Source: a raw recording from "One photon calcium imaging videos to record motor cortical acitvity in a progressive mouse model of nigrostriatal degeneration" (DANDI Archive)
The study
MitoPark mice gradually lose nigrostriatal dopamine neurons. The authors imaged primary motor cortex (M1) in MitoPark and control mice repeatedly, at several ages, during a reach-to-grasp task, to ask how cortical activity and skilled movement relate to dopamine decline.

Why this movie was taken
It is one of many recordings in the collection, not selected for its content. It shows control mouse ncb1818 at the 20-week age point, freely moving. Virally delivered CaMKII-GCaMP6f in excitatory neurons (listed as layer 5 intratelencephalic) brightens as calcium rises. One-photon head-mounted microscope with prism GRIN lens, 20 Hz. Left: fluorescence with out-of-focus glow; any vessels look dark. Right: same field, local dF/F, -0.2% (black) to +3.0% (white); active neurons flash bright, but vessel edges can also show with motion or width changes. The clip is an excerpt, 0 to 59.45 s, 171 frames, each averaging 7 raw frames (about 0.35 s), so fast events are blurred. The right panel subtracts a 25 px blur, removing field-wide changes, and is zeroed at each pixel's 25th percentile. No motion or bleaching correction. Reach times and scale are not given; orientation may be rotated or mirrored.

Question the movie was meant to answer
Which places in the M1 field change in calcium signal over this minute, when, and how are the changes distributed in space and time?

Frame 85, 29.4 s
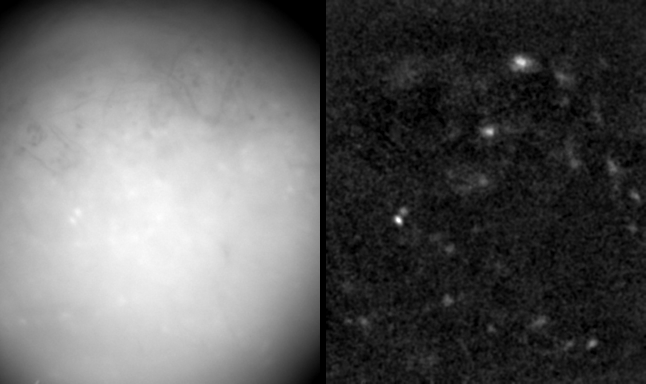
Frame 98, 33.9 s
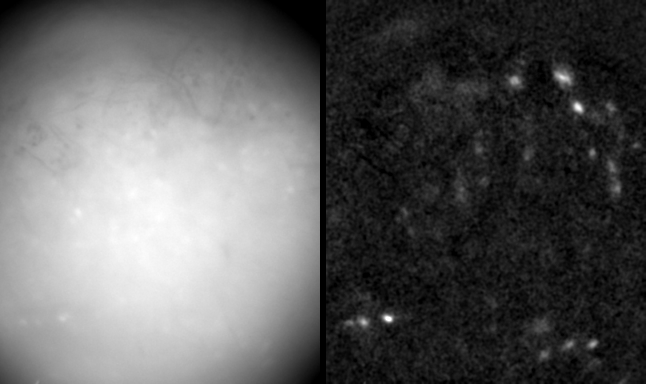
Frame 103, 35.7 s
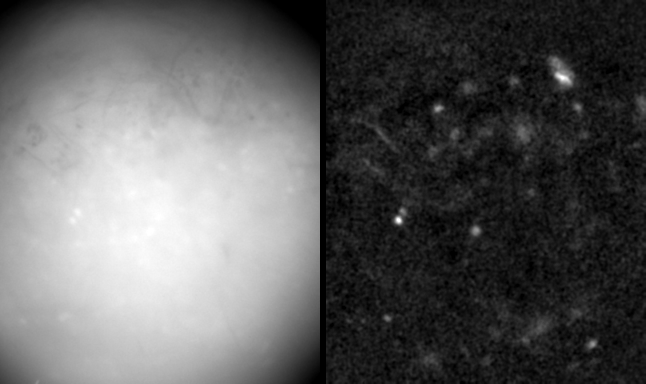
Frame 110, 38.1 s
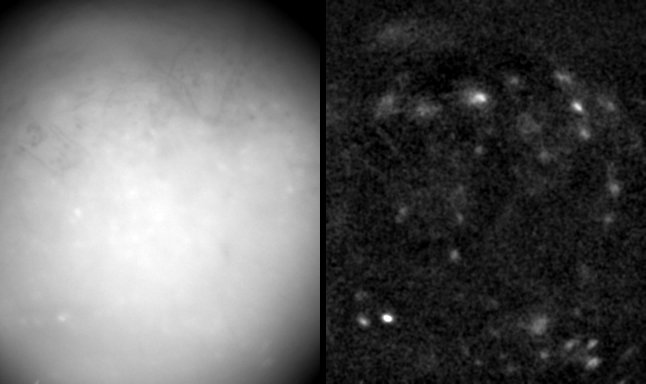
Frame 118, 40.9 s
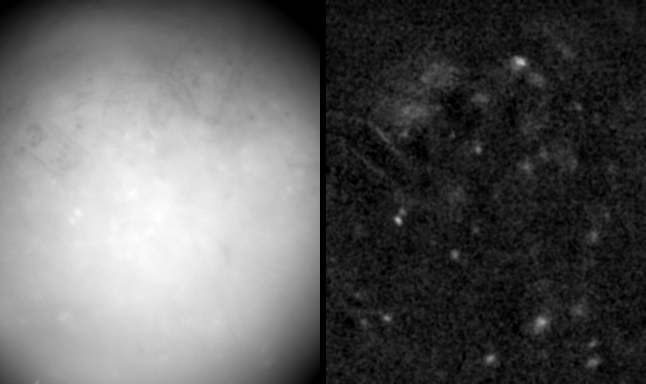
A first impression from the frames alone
A scattered ensemble is active, partly dims while another group fires, then returns about 3 s later. Seen: at 33.9 s these roughly seven sources are raised together. By 35.3-35.7 s several are faint, while the side-pair cell and a central cell are strong. At 37.1-38.1 s largely the same sources are raised again, and at 38.8 s the side-pair cell and central cell return as the ensemble weakens. The notes reported only one distant pair; the recurrence seems to cover a larger set spanning the field. Inference: two competing ensembles or a repeated behavioural motif. Caveats: one near-vessel source stays raised throughout, onsets are staggered, and I picked the set after viewing.

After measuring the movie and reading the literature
A scattered group of motor-cortex cells fires twice
In one minute of recording from one freely moving mouse, five of seven spots scattered across the motor-cortex view brightened together, partly faded while other spots were active, and brightened together again about three seconds later; why they did so was not tested.

Tests that could not be run come first: no paw video or reach times, so the behavioural cause is untested; no demixing, 20 Hz traces or whole session, so mutual suppression and onset order are untested.

What is seen. Of seven sources the reader named, five rise together near 34 s, fall by about 35.5 s and rise again near 37-38 s, by many times the noise; the unprocessed left panel agrees. The other two do not fit: one stays up throughout and one barely dips. Two other cells peak in the gap and again at 39.2 s.

Because the set was picked by eye, I tested 133 automatic sources. Frames 98 and 107 are the most alike of all pairs 2-4.5 s apart (r 0.65, maximum null 0.39). Removing motion, focus and brightness leaves 0.51 (p=0.005), with 0.03 in the gap. The return is carried by few sources: without those near the named cells it is 0.27, under the 0.38 maximum null. So this is a small scattered group, not a field-wide replay.

The group is more than one coincidence. Six sources chosen by threshold from the two events stay correlated in the rest of the minute (mean r 0.25 against 0.00), also over 150 px, and 6 of 6 pass a leave-one-out test. But full recruitment is rare: all five core sources join in 3 of 9 core peaks.

'Competing ensembles' is weaker. The two gap cells oppose the group (r -0.25 and -0.28), and 8.8% of 113 other sources do so against 1.6% by chance. Against it, one gap cell opposes it only weakly outside the window (-0.10), the early part gave r +0.14 for the reader's picks, and the gap pattern itself does not return (best r 0.12). Successive phases of a behaviour would look the same. There is no fixed rhythm.

I favour a repeated movement or posture recruiting one co-active group, as inference. Image shift follows the group in this window (r 0.50) but not elsewhere (0.04), a thin hint.

Other movies: some pattern returns above chance in 4 of 5 by one version of the test and in 3 of 5 by both; other3 includes large shifts. This does not show the same group in any other movie.

The nearest paper is the source itself: M1 clusters with different timings around reaches. Repeatable layer 5 IT activity and recurring cortical ensembles are known. What remains is one clean instance: real, but ordinary.

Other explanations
1) Two competing (mutually suppressing) groups, about 10%. For: group versus the two B cells r -0.27 (p<0.007); separately B1 -0.25 (p=0.033) and B2 -0.28 (p=0.007); and, unselected, 8.8% of 113 other sources have r below -0.25 with the group against 1.6% in shifted traces (95%: 4.4%). Against: mean r with those 113 is only -0.02; B1 outside the window is only -0.10; with the reader-picked core, f1-70 gave r +0.14, with the blind-picked set -0.08 and -0.13; B1 and B2 are not correlated with each other outside (-0.13); the B pattern does not return. Anticorrelation also follows from different phases of one behaviour, so suppression is untested.
2) Motion, focus, brightness or vessel-edge artefact, under 5%. For: in-window shift covariance; vessel lines brighten. Against: shifts 0.1-0.3 px, contrast sd 1%, and r stays 0.51 after regressing all; 0.59 without the vessel zone.
3) Chance overlap of independent bursts, under 5%.
4) One sustained active state with an incomplete dip, about 15%. For: A1 and A6 keep about 30-35% of peak, A5 stays up, onsets staggered. Against: A2 and A4 fall near baseline while others take over.
5) Crosstalk or processes of one neuron: possible for close members (23, 41, 49 px), unlikely for those 150-300 px apart.

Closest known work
Nearest: PMC13252005 (opened, passages). Same dataset; clusters of M1 cells active at different reach phases would make one group give way to another and return at the next reach. Differs: grasp-aligned averages, not single returns. 
PMC10601372 (opened, passages): a subset of M1 layer 5a IT neurons repeats its activity from lever-pull to lever-pull with high trial-to-trial correlation; head-fixed two-photon with known movement.
PMC8376248 (opened, passages): cortical ensembles recur above shuffle within sessions and across weeks; visual cortex layer 2/3.
PMC11015011 (abstract only): visual onsembles and offsembles, one inactivated when another fires. PMC9620742 (abstract only): movement-invariant and movement-specific layer 5B activity.
Left as new: only this instance, a scattered co-active set returning within 3.5 s in one control mouse.

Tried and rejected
Repeated frames: minimum frame difference 0.87 grey levels, none identical; right-panel saturation 0.012%. Display processing: left panel shows the same pattern. Motion, focus, brightness: regressed out. Vessel zone as driver: rejected. Periodicity: core intervals 8.0, 7.7, 4.6, 4.2, 3.5, 2.1, 7.0, 9.1 s, no rhythm. Fixed onset order: cannot be judged at 0.35 s frames. Replay of the whole A-B-A-B cycle: rejected, B best r 0.12. Whole-field recurrence: not supported once the named cells are removed (0.27, maximum null 0.38). Positive control: the same return measure finds clear cases in other2 and other3 and none in other5.
Could the making of the movie produce it? Averaging 7 frames blurs onsets and could make staggered firing look joint, but cannot create a dip and return over 9 frames. The 25 px blur subtraction can make local, not 150-300 px, relations, and the left panel agrees. Excerpting limits the count to one minute and cannot create the return.

